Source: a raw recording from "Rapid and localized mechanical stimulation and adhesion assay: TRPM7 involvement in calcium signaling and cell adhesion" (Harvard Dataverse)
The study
The authors vibrate the soft gel beside single human umbilical vein endothelial cells (HUVECs) with a glass probe and record intracellular calcium. One series varies the gel coating; the other compares siRNA against the ion channel TRPM7 with non-targeting siRNA.

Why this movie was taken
It is one of many single-field recordings, collected to compare conditions; it was not picked as an example. These cells had non-targeting (control) siRNA 2 days earlier and sit on fibronectin-coated 20 kPa polyacrylamide at 37 C. Left: DIC. Right: same field, YPet/ECFP ratio of the Cameleon sensor (higher = more calcium), log colours: blue 1.5 or less, cyan 2.0, green 2.7, yellow 3.7, red 5 or more. Brightness follows sensor fluorescence; colour in dim areas is unreliable. 40x widefield, pixel size about 0.4 µm (inferred). 20 unevenly spaced frames, 0-507 s: every 30 s to 150 s (frames 1-6), 6-8 s apart from 234 to 267 s (frames 7-12), then every 30 s. The stimulus falls in the unfilmed gap between frames 6 and 7; vibration is not filmed and probe position is not logged. Fluorescence is smoothed and background-subtracted, without bleach or drift correction.

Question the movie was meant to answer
Does the calcium ratio differ before and after the vibration and, if so, where and for how long?

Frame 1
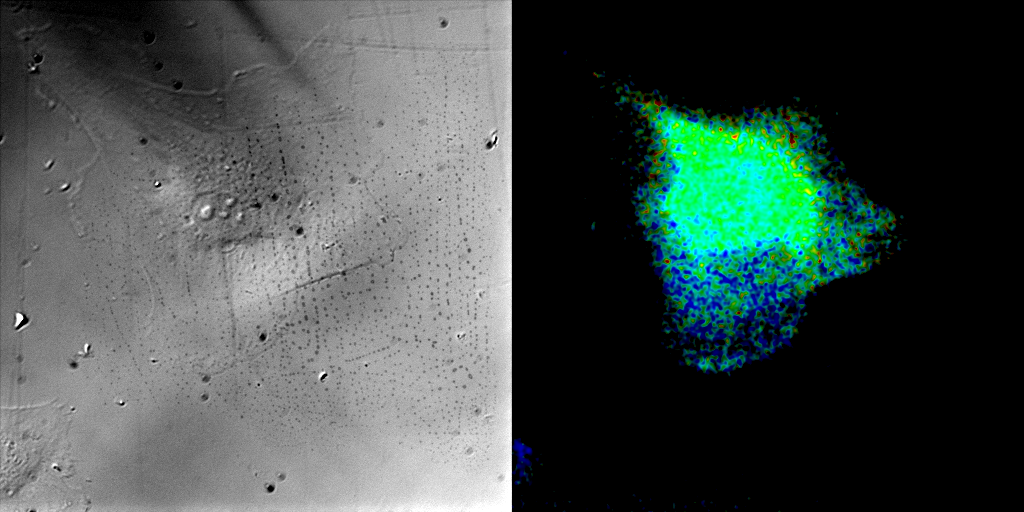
A single endothelial cell has spread over the fibronectin gel, gripping it through integrins that link to its contractile actin cytoskeleton. Its cytosolic calcium is set by a balance: calcium enters through plasma-membrane channels and is released from the ER through IP3 receptors, while SERCA and plasma-membrane pumps and exchangers remove it. In earlier work on HUVECs, vibrating the gel opened stretch-activated channels, and the entering calcium triggered further ER release through PLC and IP3 (PMC3203865). Vibrating the gel will test that route. Control siRNA should leave TRPM7 in place, so the cell should keep its normal mechanosensing machinery. Cameleon reports the result: calcium-bound calmodulin wraps around its partner peptide, raising energy transfer from ECFP to YPet.

Now the cell looks unstimulated, with a ratio of about 2 to 2.7 that is fairly even across the thick, sensor-rich cell body and shows no local hotspot or wave. This fits resting calcium, though one frame cannot show whether it is stable. The thin surrounding lamella reads lower and speckled, but it holds too little sensor for that to establish a real calcium gradient. DIC shows a granular, vesicle-rich centre, probably the perinuclear region, within broad, flat cytoplasm. A neighbouring cell at the field's edge gives little sensor signal.

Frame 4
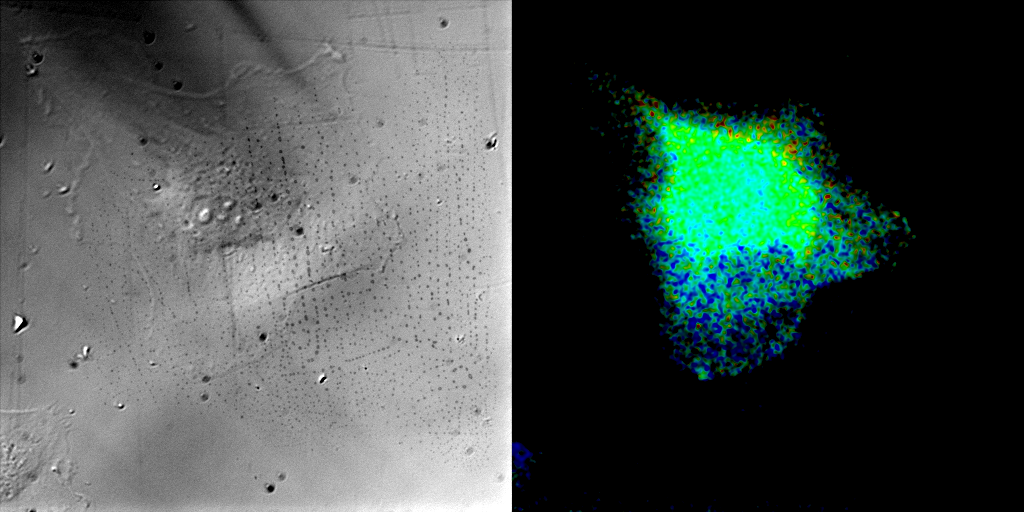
The cell holds its cytosolic calcium steady before the stimulus, so channel influx and ER leak are probably matched by SERCA and plasma-membrane extrusion. The Cameleon ratio over the thick cell body averages about 2.3 and varies by only about 1% through 90 s, without a wave or spontaneous spike, though a transient shorter than the 30 s sampling could be missed. The lower lamella is just as steady, near 1.9. High-ratio flecks along the upper and right borders of the body shift from frame to frame where sensor signal falls off steeply, so they don't establish calcium entry there.

The cell is quiet in calcium but not inactive: DIC shows the thin margin at its right-hand tip becoming more folded without extending outward, while the ridge beyond the upper side of the body gathers into a forked knot at its far end. This is probably actin-driven ruffling, proceeding without a detectable cell-wide calcium rise. The upper ridge lies outside the sensor signal, so it could be very thin lamella of this cell or part of a neighbour.

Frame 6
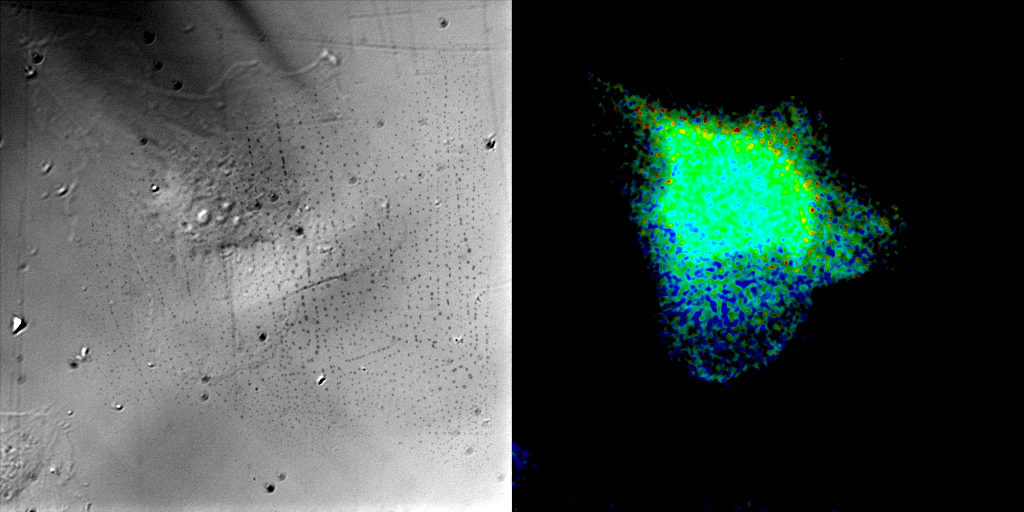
The cell holds its calcium balance through 150 s: the Cameleon ratio over the thick body stays near 2.3 and over the lower lamella near 1.9, with no wave or whole-cell rise. That gives the coming stimulus a stable baseline, although sampling every 30 s could still miss a brief transient.

Individual high-ratio flecks change, but as a group they keep to the upper and right borders of the body, about as densely as at 90 s. Sustained calcium entry there is conceivable. An offset between the YPet and ECFP images is likelier, since the opposite borders read low and nothing spreads inward.

The right-hand margin has lost much of its folded outline in DIC, and the sensor-filled tip ends slightly further back. The ruffle may have flattened or begun to retract as actin turned over, but other thin margins also fade, so a focus shift probably explains part of this. The upper ridge remains and is only slightly reshaped.

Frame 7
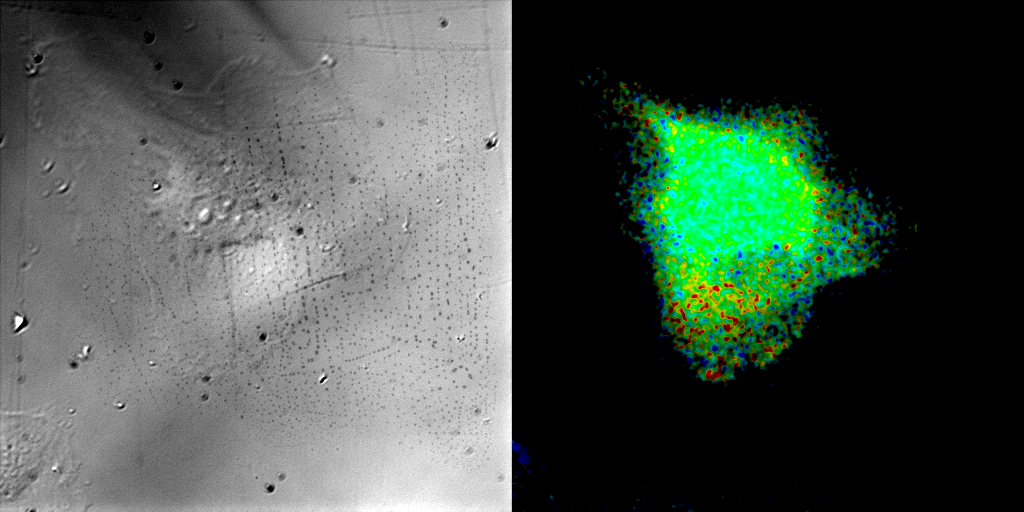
The cell has now been through the vibration, and by 234 s calcium is raised most in its lower lamella and progressively less toward the far side of the body. The lamella's median ratio has gone from about 1.9 to 2.8, with a third of it above 3.2. The neighbouring part of the body is up by roughly 10%, the middle by about 6% and the far upper part by only 1-3%; the right-hand lamella is up by about 10%. This is probably calcium that entered through stretch-sensitive channels opened near strained adhesions, perhaps with some ER release, then spread into the body while buffers, SERCA and membrane pumps held it down. In other HUVECs on vibrated gels, chelating extracellular calcium abolished most responses, and emptying the ER or blocking PLC left mainly local ones (PMC3203865), so a local response would fit entry with little ER amplification.

The onset and any earlier whole-cell peak fell in the unfilmed gap. The lobe is sensor-poor, but equally dim margins elsewhere changed far less, and the smooth grading into the bright body argues against a background or channel-offset artefact. DIC shows no clear retraction.

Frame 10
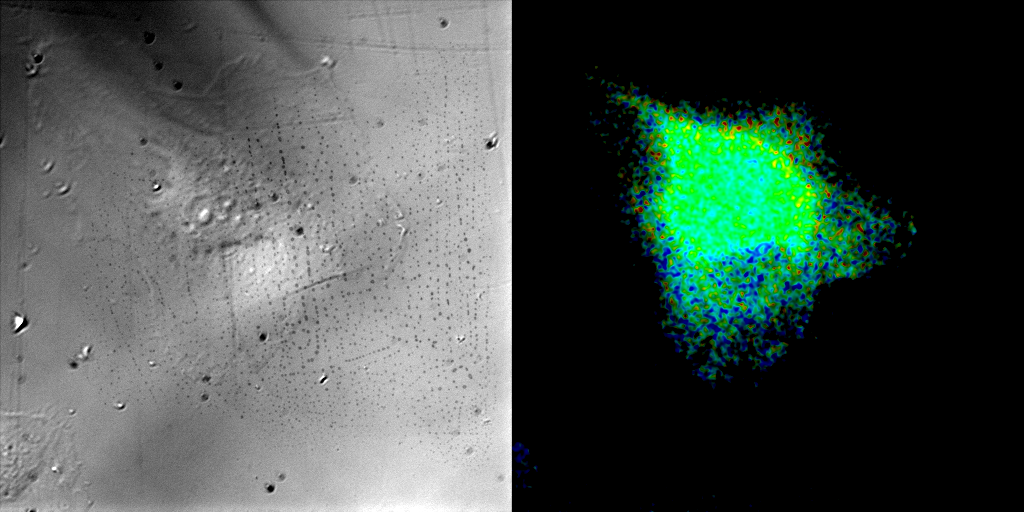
The cell is clearing calcium from its lower lamella. The excess over the resting ratio halves in the first 6 s after filming resumes and is down to about a fifth by 252 s, 18 s later, when the lobe reads about 2.1 against a rest level of 1.9. The outer lobe loses its excess a little faster than the part nearer the body, where patches of higher ratio persist. The small rise in the body also eases slightly and no wave crosses it.

This staged decay strengthens the case for a real, local calcium rise after the vibration. SERCA and plasma-membrane pumps and exchangers are probably removing the calcium, helped by the thin lamella's large membrane area per volume and dilution into the body.

As the ratio falls, the outer part of the lobe also loses about a quarter of its pre-stimulus Cameleon signal, and its detectable edge draws back by roughly 7-10 µm on the side away from the right-hand lamella, while the inner lobe keeps its signal. The outer lamella is probably thinning or withdrawing. In migrating cells small local calcium rises activate myosin through MLCK and favour such retraction (PMC4421034), but a small background change would exaggerate the loss where sensor is scarce, and DIC does not resolve it. At the right margin the fold bends into a sharp zigzag, probably ruffling.

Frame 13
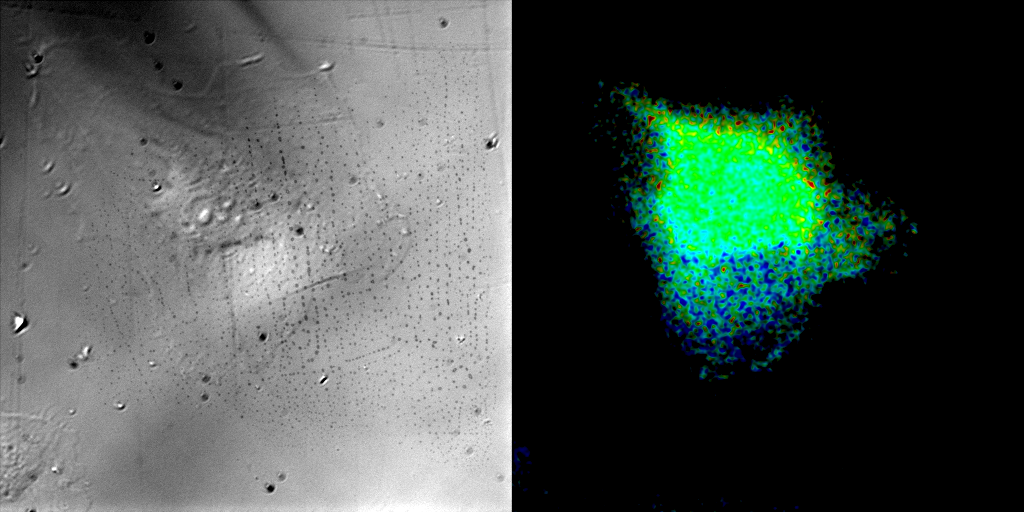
The cell has almost finished clearing the extra calcium from its lower lamella by 297 s. The lobe holds a plateau near 2.1 from 252 to 267 s, with scattered higher-ratio patches nearest the body and in mid-lobe, then settles at just under 2, within about a tenth of the initial excess above rest. Those patches did not spread, so they don't show a second release. This slow tail after a fast fall would fit pumps working more slowly as calcium nears rest, with buffers giving up their last load. The body stays about 4% above its pre-stimulus ratio, with no delayed wave; that could be a slow calcium tail or unequal bleaching of the two fluorophores.

The margins keep remodelling without a matching calcium change. In DIC the lower flank of the right-hand tip becomes a smooth arc while small folds remain on its upper flank. The ridge beyond the body's upper side raises a short, rod-like fold along its length, and the bright knot at its end moves about 2 µm toward the body, probably actin ruffling on a margin that is starting to withdraw.

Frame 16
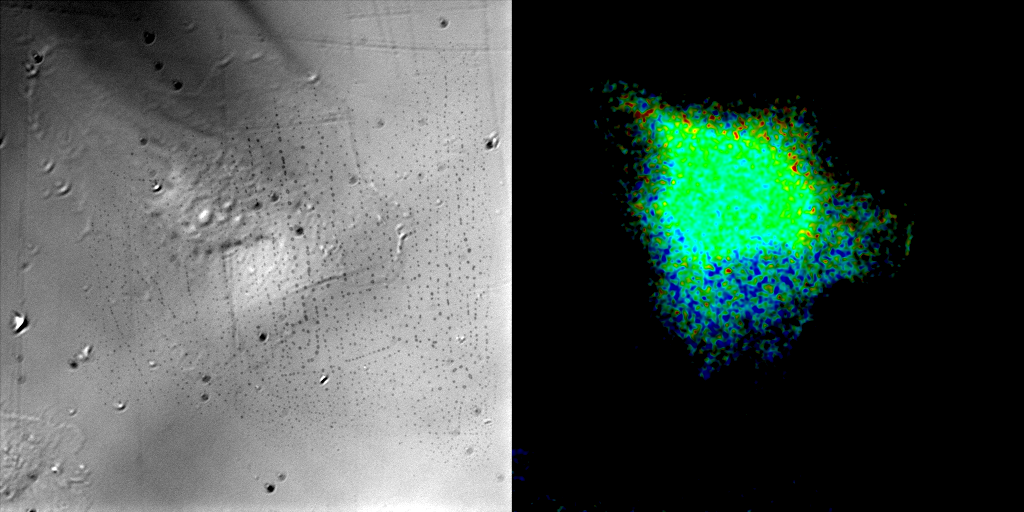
The cell stays close to calcium rest while its thin margins keep moving. From about 297 to 387 s on the recording schedule, the lower lamella keeps a median ratio of about 1.9 to 2, with only frame-to-frame flicker, and the thick body holds near 2.4. There is no second rise or wave at this sampling, so the response looks like a single transient centred on one lamella rather than the start of oscillations. Influx and ER leak are probably again matched by pumping.

At the right-hand tip, the small folds on the upper flank draw together by about 357 s and stand up as a long, sharp fold by 387 s. A thin strip of Cameleon signal appears at the same place, so this ruffle belongs to the labelled cell: folding probably stacks enough cytoplasm for its sensor to be detected. The strip's ratio, near 2.7 at most, is too dim to show raised calcium. Branched actin growth, followed by folding back of a poorly anchored edge, probably drives it.

Beyond the body's upper side the rod-like fold flattens and the knot at the end of the ridge moves about 7 µm in toward the body, so that margin is retracting, at roughly 4-5 µm per minute.

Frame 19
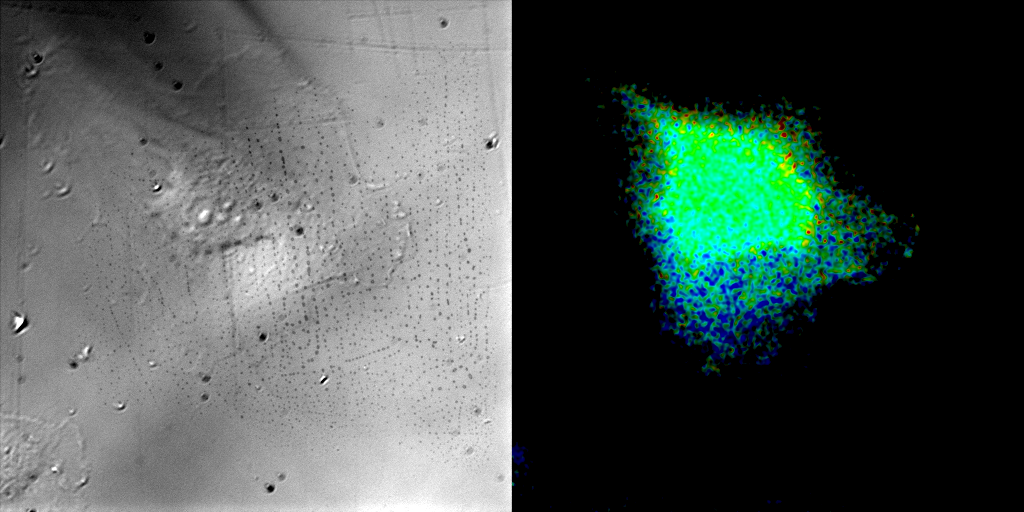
The cell stays close to calcium rest while its right-hand edge keeps turning its ruffle over. By the recording schedule (387 to 477 s), the fold lengthens around the tip by 417 s, breaks into short pieces by 447 s, and by 477 s leaves a thinner arc at the tip with small folds still on its flanks. Branched actin probably pushed up the poorly anchored edge, then partly disassembled as the membrane settled. The Cameleon strip breaks into faint specks with the fold, and a brighter speck sits at the tip again by 477 s, which supports local thickness, rather than calcium, as the reason it became visible. Beyond the body's upper side the knot on the ridge moves a few micrometres further in by 447 s and then fades, so that retraction is ending.

The thick body drifts down from about 2.40 to 2.38, and the lower lamella stays near 1.9, with no second rise. Ruffling therefore proceeds without a detectable cell-wide calcium signal. The likely vibration response remains one transient centred on the lower lamella, about four-fifths over within 20 s of the first post-stimulus frame. The outer lamella's sensor signal keeps shrinking, as if it were still thinning or withdrawing. High-ratio flecks still hug the body's upper and right borders, as before the stimulus, consistent with channel offset.

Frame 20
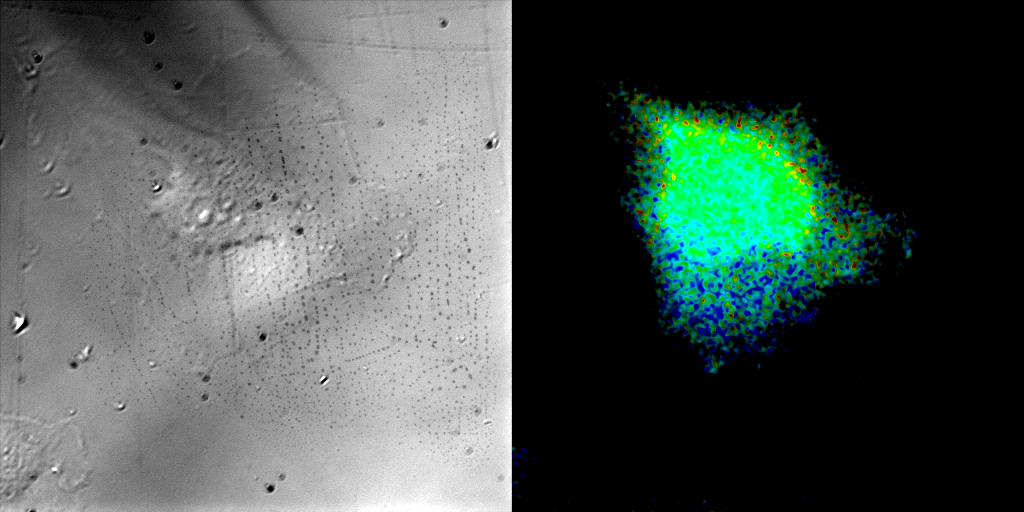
The cell ends the recording at calcium rest: from 477 to 507 s its thick body averages just under 2.4, within about 2% of its pre-stimulus level. Its lower half reads slightly lower, too small a shift to separate from bleaching. The lower lamella gains a few scattered high-ratio flecks, within its usual flicker, so there is no second rise.

The right-hand edge is still remodelling: the thin arc has become a short, beaded fold just inside the tip, while the fold above it fades, so actin probably keeps turning over there. The neighbour's edge also refolds.

The vibration was thus probably followed by one calcium rise, strongest in the lower lamella and grading weakly into the body, already falling when filming resumed and almost gone from the lamella by 297 s. Stretch-activated entry fits, but its channel, including TRPM7, and any earlier whole-cell peak remain unknown. The lobe's dimness leaves its exact size uncertain, although margins just as dim changed far less.

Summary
This endothelial cell grips its fibronectin-coated gel through adhesions linked to contractile actin. Channel entry and ER leak or release raise its calcium; SERCA and plasma-membrane transporters lower it. From 0 to 150 s these were apparently balanced: the body's Cameleon ratio averaged 2.3 and the thin lower lamella about 1.9. At 234 s, after the unfilmed vibration, the lamella read about 2.8, and the rise graded into the body: roughly 10% beside the lamella, 6% in the middle and 1-3% at the far side. The lamella's excess halved within 6 s, was down to about a fifth by 252 s, held there to 267 s, and was nearly gone by 297 s; the body eased back more slowly, over minutes. Stretch-activated entry followed by spread, pumping and buffering would explain this, but the mechanism was not tested. No second rise appeared by 507 s. In the 18 s after filming resumed, the outer lower lamella also lost sensor signal and its detectable edge drew back. Meanwhile the right-hand edge kept ruffling, probably by actin turnover: small folds gathered into a long one by 387 s, broke up by 447 s, and folded again by 507 s. A thin ridge beyond the body's upper side retracted by about 10 µm between 297 and 447 s. (Times follow the recording schedule; labels 133, 240 and 400 s are 150, 252 and 387 s.)

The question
The movie answers partly. The calcium ratio was higher after the vibration, strongly in the lower lamella and slightly in the body and right-hand lamella. Frames 1-6 (0-150 s) give the baseline, frame 7 (234 s) the rise, frames 8-12 (to 267 s) the decay, and frame 13 (297 s) the near-return of the lamella. The rise was largely over within about 20 s of frame 7; its true duration and peak are unknown because onset fell in the 150-234 s gap, which could also hide a whole-cell spike. Low sensor signal makes the lamella's ratio imprecise, but equally dim margins elsewhere changed far less, so a background or focus artefact is unlikely. Two other control cells also showed a hotspot at one end when filming resumed. In earlier HUVEC work most vibrated cells responded globally, and responses became mainly local when ER release was blocked (PMC3203865), so this cell may have had little ER amplification. One cell, with no unstimulated control or TRPM7 knockdown here, cannot establish cause or channel.

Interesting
1. The right-hand edge keeps folding and unfolding throughout, before and after the stimulus, without a matching change in body calcium. Ruffling may not need a global calcium signal. I am fairly confident about the folding, less about its calcium independence, since the edge is too dim. Membrane-targeted calcium and actin reporters, with calcium buffering by BAPTA, would test this.

2. The outer lower lamella loses about a quarter of its sensor signal, and its detectable edge retreats by roughly 7-10 µm, within 18 s of frame 7, just as its calcium falls; it shrinks further by 507 s, while the inner lamella keeps its signal. Local calcium rises can drive retraction through MLCK and myosin (PMC4421034), so the calcium signal may have made this edge withdraw. Confidence is low to moderate: whole-cell bleaching would not be so local, but a small background change would exaggerate the loss. A membrane dye, with and without vibration and with a myosin inhibitor, would test it.

3. The lower lamella reads below the body before the stimulus and again after recovery. Migrating cells can hold calcium lower at the front through stronger plasma-membrane pumping (PMC4421034), so a real gradient is possible, but background error at low sensor signal is an alternative, and equally dim margins do not all read low. A calcium-insensitive Cameleon, plus ionomycin calibration at high and zero calcium, would test it.

